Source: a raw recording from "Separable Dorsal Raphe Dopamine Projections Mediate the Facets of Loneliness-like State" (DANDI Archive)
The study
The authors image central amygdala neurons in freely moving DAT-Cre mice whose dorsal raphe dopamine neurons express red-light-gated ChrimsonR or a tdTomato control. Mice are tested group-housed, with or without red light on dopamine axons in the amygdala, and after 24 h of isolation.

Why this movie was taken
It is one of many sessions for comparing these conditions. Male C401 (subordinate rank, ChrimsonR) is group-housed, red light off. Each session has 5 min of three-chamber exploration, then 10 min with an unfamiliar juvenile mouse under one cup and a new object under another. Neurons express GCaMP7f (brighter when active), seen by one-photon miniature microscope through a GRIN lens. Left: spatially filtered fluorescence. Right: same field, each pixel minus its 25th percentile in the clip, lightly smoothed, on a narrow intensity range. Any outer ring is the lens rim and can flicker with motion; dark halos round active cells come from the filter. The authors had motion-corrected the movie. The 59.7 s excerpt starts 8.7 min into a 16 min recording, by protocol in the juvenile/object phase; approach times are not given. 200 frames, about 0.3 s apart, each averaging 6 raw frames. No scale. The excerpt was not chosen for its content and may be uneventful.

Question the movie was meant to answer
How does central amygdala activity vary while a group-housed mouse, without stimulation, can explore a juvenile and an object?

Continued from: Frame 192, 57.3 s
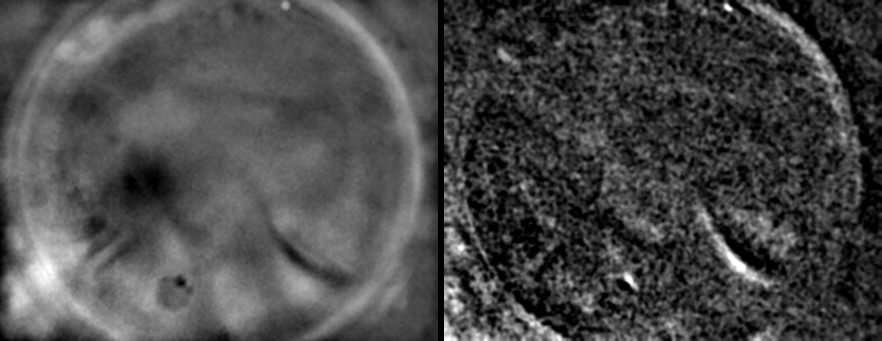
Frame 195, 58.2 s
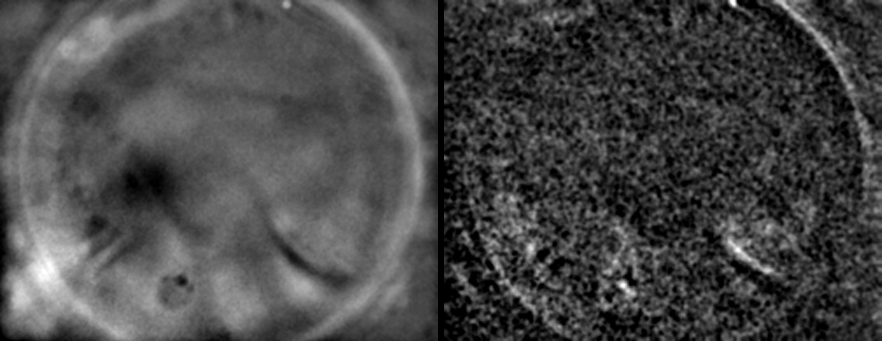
Amygdala activity probably persists between the probable vessel and the nearby lens rim, and this interval tests that site well. The soft-edged signal stays visible through the strong offset at 57.3 and 57.6 s, remains at 57.9 s when the tissue is almost at rest, and is still there, more diffuse, after the tissue swings the opposite way by 58.2 s. Displaced background should vanish or reverse, so repeated or sustained firing in out-of-focus neurons, small clusters or neuropil fits better. A slow change in focus or local blood absorption beside the vessel remains possible.

The signal near the lens edge does follow movement: its area is dark at 57.3 and 57.6 s, faint at rest and brighter at 58.2 s. Above the round structure, a weaker signal holds its level through all these positions, which supports continuing activity at the earlier active site, although by 58.2 s it merges with the structure's brightened outline. The faint mid-field site also persists but is slowly weakening. No field-wide recruitment is visible.

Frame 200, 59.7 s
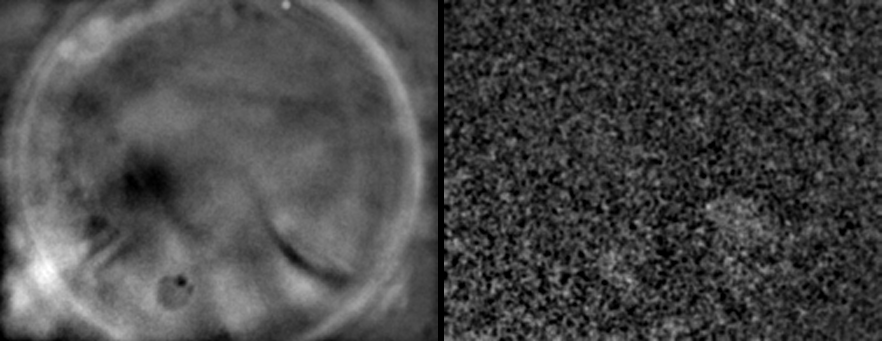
Amygdala activity probably continues, but is waning, as the tissue comes to rest. The reversed offset peaks at 58.5 s, then the lens-rim offset, the probable vessel's bright edge and the signal near the lens edge largely collapse by 58.8 s, as displaced background should.

The soft-edged signal between the vessel and the nearby rim survives this collapse. It is diffuse at 58.8 and 59.1 s and stands almost alone at 59.7 s because the vessel has become nearly neutral, not because it has grown. The two compact spots of 53.7 to 57 s have faded to about half, while the brightest part has moved closer to the vessel, near the place of the broad signal at 42.0 s. This could mean a neighbouring cell or neuropil taking over as the first sources decay. Its closeness to the vessel keeps a slow focus or blood-absorption change possible. Present continuously since 53.1 s, the signal fits repeated or sustained firing better than one GCaMP7f transient.

A weaker signal beside and above the round structure also outlasts the shift, supporting renewed activity there. Activity still looks sparse and local, and without behavioural timing it cannot be tied to the juvenile or object.

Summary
Central amygdala neurons are mostly GABAergic and inhibit one another, which can keep activity sparse. Firing lets in calcium, so GCaMP7f brightens quickly and fades more slowly. In this minute most visible change came from tissue rocking against the lens, probably with head or body movement. The lens rim and the probable vessel shifted in opposite directions, one way (50.7–51.0 s) or the reverse (28.8, 47.1 s), and the signal near the lens edge is almost wholly explained by that shift.

For the first 35 s only weak candidates appeared, chiefly between the round structure and the vessel at 10.5–11.4 s and in mid-field at 27.0–28.2 s. A soft patch above the small round structure then emerged at about 35–36 s, held a plateau to about 40 s and declined to baseline by about 47 s. The site nearer the vessel was active again at about 36.3 and 49.8 s. An upper-field site gave the cleanest transient, starting at 41.7 s, peaking at 42.0 s and halving within about a second. From 53.1 s a signal between the vessel and nearby rim stayed on to the end, overlapping with an upper-field patch, the site above the round structure and a mid-field site. These are probably firing in out-of-focus neurons, small clusters or neuropil. No field-wide recruitment was visible.

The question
The movie answers this only partly. Without red light, this group-housed mouse's amygdala probably showed sparse, local activity that changed site and lasted from about a second to more than ten, busiest from 36 to 44 s and after 53 s. The best evidence is 36.9–42.6 s, especially 39.3 and 42.0 s, and 53.1–57.9 s, especially 55.2 and 57.9 s, because those patches kept their places while the tissue moved or rested. The frames at 28.8, 47.1 and 51.0 s show how readily movement imitates activity. No individual soma was resolved, although other sessions of this mouse show brighter, more compact cells, so the focal plane or the active cells probably differ here, and weak firing could be missed. Approaches were not timed, so activity cannot be assigned to juvenile, object or movement. One excerpt cannot show any effect of dopamine stimulation or isolation.

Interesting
1. Activity may be sustained and locally shared. The patches are soft-edged, several last or recur for seconds, and two pairs started together (upper field and beside the vessel at 41.7–42.0 and 53.1 s). This could mean clustered firing, shared input to neuropil or blurred neurons. Confidence is moderate for activity, low for its source. Two-photon imaging with a calcium-independent reference would help.

2. Firing may be linked to movement or arousal, but this excerpt does not show it. Patches began during both rocking and near-rest, many swings recruited none, and activity did not rise with the speed of displacement. Confidence is low. Head-mounted accelerometry and synchronized video, compared with time-shifted controls, could test this.

3. The vessel changes on its own. It darkened for one to two seconds at about 11.4–12.6, 17.1–18.0, 24.0–25.2, 36.6 and 51.6–52.2 s, partly independently of the sideways shift, which suggests varying blood content or width, or changes of focus. Some episodes fell close to candidate activity and others did not, and the overall relation was weak. A systemic arousal change is at least as likely as local coupling. Confidence is low. A labelled plasma tracer or haemoglobin-sensitive reflectance, recorded with GCaMP7f, could separate these.

